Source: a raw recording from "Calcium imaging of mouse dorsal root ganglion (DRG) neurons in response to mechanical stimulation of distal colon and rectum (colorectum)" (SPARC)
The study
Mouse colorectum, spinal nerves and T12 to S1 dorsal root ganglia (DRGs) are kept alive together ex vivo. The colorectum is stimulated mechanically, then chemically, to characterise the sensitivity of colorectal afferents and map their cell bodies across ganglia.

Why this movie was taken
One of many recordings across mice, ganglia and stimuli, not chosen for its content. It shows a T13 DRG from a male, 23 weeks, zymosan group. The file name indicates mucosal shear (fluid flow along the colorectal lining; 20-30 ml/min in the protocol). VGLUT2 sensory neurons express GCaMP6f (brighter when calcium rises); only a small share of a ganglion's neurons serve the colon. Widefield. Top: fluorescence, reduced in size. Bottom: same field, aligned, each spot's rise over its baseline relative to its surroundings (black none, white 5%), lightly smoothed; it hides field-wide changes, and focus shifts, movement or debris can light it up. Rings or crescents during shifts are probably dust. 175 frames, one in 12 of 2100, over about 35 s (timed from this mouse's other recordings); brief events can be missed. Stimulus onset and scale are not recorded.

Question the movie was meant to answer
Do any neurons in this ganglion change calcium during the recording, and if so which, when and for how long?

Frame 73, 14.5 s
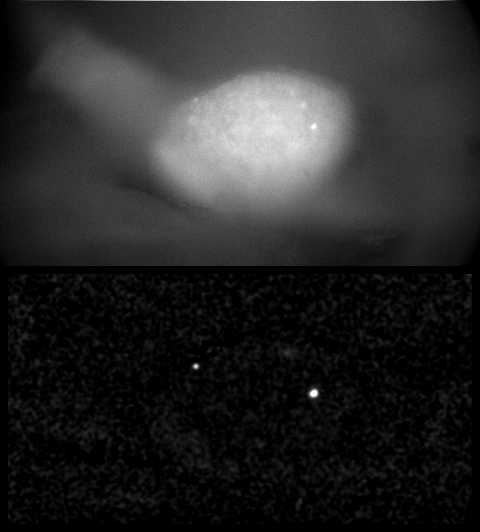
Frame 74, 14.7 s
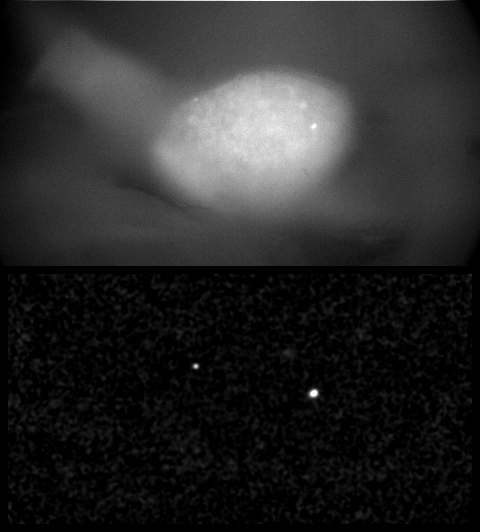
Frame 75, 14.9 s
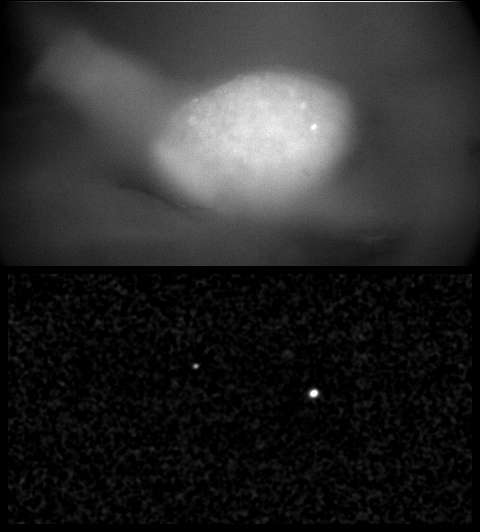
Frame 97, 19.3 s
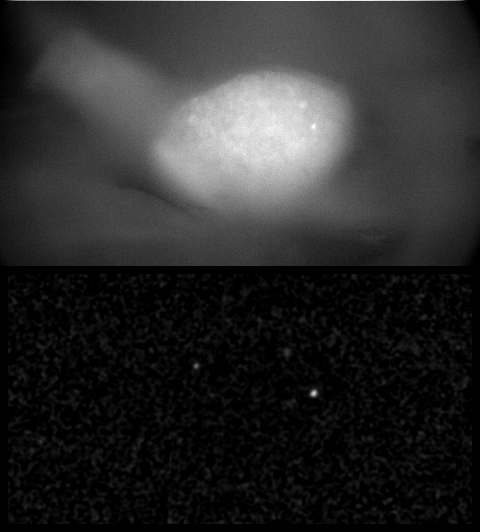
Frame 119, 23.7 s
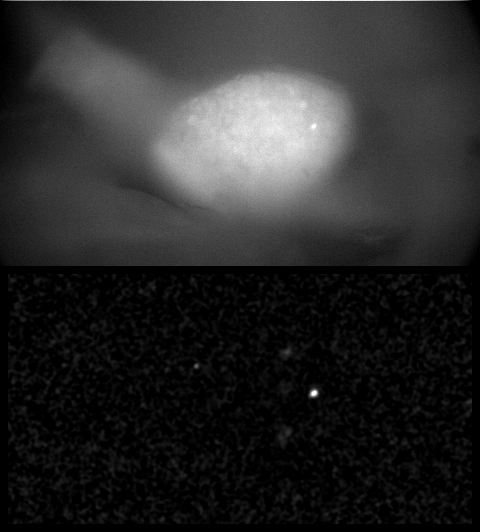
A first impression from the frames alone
Late-onset burster that keeps firing for about five seconds after the tissue comes to rest. Seen: the soma is silent until about 11.7 s, loads in steps to about 4.5% by 14.5 s, clears by 16.3 s, then shows repeated humps from 18.7 s. These continue in still tissue (about 26.5, 28.0, 29.4 and 31.2 s) and vanish by about 32.6 s. The last humps are spaced roughly 1.4-1.8 s apart, so they are fairly regular. Inference: this could be an after-discharge, drive from colon contractions that follow flow, or intrinsic bursting. It also bursts under distension, so it is not selective for shear.

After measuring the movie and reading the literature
Gut sensory neuron fires on after flow
One small sensory neuron in a mouse spinal ganglion starts firing late while fluid seems to run through the colon and gives five more brief signals in the four seconds after the tissue stops shaking; they look like slow single impulses about one second apart, loosely regular at most, and their cause was not tested.

What could not be tested comes first: there is no pressure trace, colon video, drug, nerve cut or unstimulated recording, so the cause of the late firing is unknown, and the tail was seen in one cell in one recording.

The cell itself is real. A small soma near the trunk-side margin stays dark for 11.5 s, brightens in steps to 14.5 s, clears, restarts at about 18.5 s and fluctuates until about 32 s. Jitter of the image runs from 4.2 to 27.2 s, and 4 of 4 shear movies start jittering at 4-6 s, so I infer that this marks flow. In the still tissue afterwards, five events above 3% follow, against none in the other six active cells measured and five in 0 of 200 margin-matched control spots. 

Could processing have made it? The events are in the deposited fluorescence as well as in the smoothed difference panel. Smoothing did merge events at 28.8 and 30.5 s into their neighbours, which produced the reader's 1.4-1.8 s spacing. Keeping one frame in 12 (0.2 s) hides doublets and blurs intervals.

Corrected intervals are 0.6-1.6 s, mean 1.04 s. Regularity is mixed: peak-picking and the spectrum do not differ from random events, though the spectrum had little power; deconvolved intervals are more regular than random, p=0.025, in a post hoc test of nine events. A loose cadence is possible; strict clockwork is unlikely. 

Most events are about 4-6% and decay in 0.5-0.75 s. The paper gives single-spike transients above 3.5% and flow-evoked spikes usually below 2 Hz. Single impulses near 1 Hz are therefore a simpler reading than bursts.

The same soma fires in 1 of 3 other movies of this ganglion, the probable distension recording at the same plane; the other two are at another plane. This fits the paper's class responding to both stimuli, if file names are read correctly.

Gut-wall drive is my preferred cause (55%): the listed solution has no nifedipine, and held stretch alone can sustain firing. Against it, the response starts 7 s after jitter and pauses, neighbours show no matching tail, and correlation with the nearest candidate is inside controls. Spontaneous, intrinsic and membrane after-discharge explanations share most of the rest. In 2 of 3 other shear movies other cells are active after jitter ends, some starting then, so such activity is not special to flow.

Nearest known work is PMC7991386. What is left as new is a four-second tail in one cell: low interest unless it repeats with pressure recorded.

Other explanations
1. Movement, focus or edge artefact: shift SD 0.04 px and 0 of 200 margin controls with five events. Against dismissal: the margin site is noisier than interior controls (0.0081 against 0.0051). Under 3%. 
2. Membrane after-discharge of ending or axon: fits the tail; not separable from wall drive without pressure. 15%. 
3. Irregular spontaneous firing unrelated to flow: for it, no tight lock to flow and other cells starting after flow; against it, silent baselines in both recordings. 18%. 
4. Intrinsic rhythmic firing: for it, CV 0.29 against random 0.49, p=0.025; the value matches a 1.04 s cadence with 25-35% jitter. Against it, peak-picking and spectrum not significant, and near-clock timing (5-15% jitter) would give a CV this high in only 7-8% of simulations. 10%. 
5. Common drive by contractions (a form of wall drive): a neighbour at (268,102) peaks near 25.3, 26.8, 28 and 29.5 s, but r=0.16 and 0.07, inside controls, and it has no event above 3% in the tail. Neither shown nor excluded. The bright cell correlates r=0.46 late although its processed trace is zero, so such correlations are unreliable here.

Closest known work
Nearest: PMC7991386 (opened in passages): same group, preparation and indicator; sub-2 Hz flow-evoked single spikes in T12-S1 DRGs, and cells responding to both stimuli. Left as new: only that one such cell continues for about 4 s after apparent flow offset, in one recording. 
PMC6513768 (opened in passages): same method in L5-S1; single action potentials validated electrically, few spikes per stimulus, nifedipine present; no tail found in the passages read. 
PMC3791392 (opened in passages): held stretch gives ongoing firing of rectal endings with nifedipine, so wall stretch can sustain firing without contraction; differs in stimulus and recording site. 
PMC6288476 (opened in passages, review): muscular and muscular/mucosal afferents respond to contraction and distension; it says muscular/mucosal afferents are absent from splanchnic supply, whereas PMC7991386 classifies thoracolumbar ones. 
PMC5739434 (abstract only): bladder contractions drive afferent firing in rat; other organ.

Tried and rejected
Movement or edge artefact: rejected by shift tracking and 200 margin-matched controls. Clock-like rhythm: tested by peak intervals, spectrum and deconvolved intervals with power simulations; results mixed. My first version said no regularity measure was significant; the added test gives p=0.025, so that was narrowed. Common drive with neighbours: not established. Field dimming of about 10% at 8.3-15 s spans the first volley and its recovery coincides with that volley's fall; the tail comes long after, so it is unaffected, but the timing of the first fall may share a cause. Checks failed; a check gave usable decay fits first. Not run: full-rate timing, saline shear controls, distension step timing.

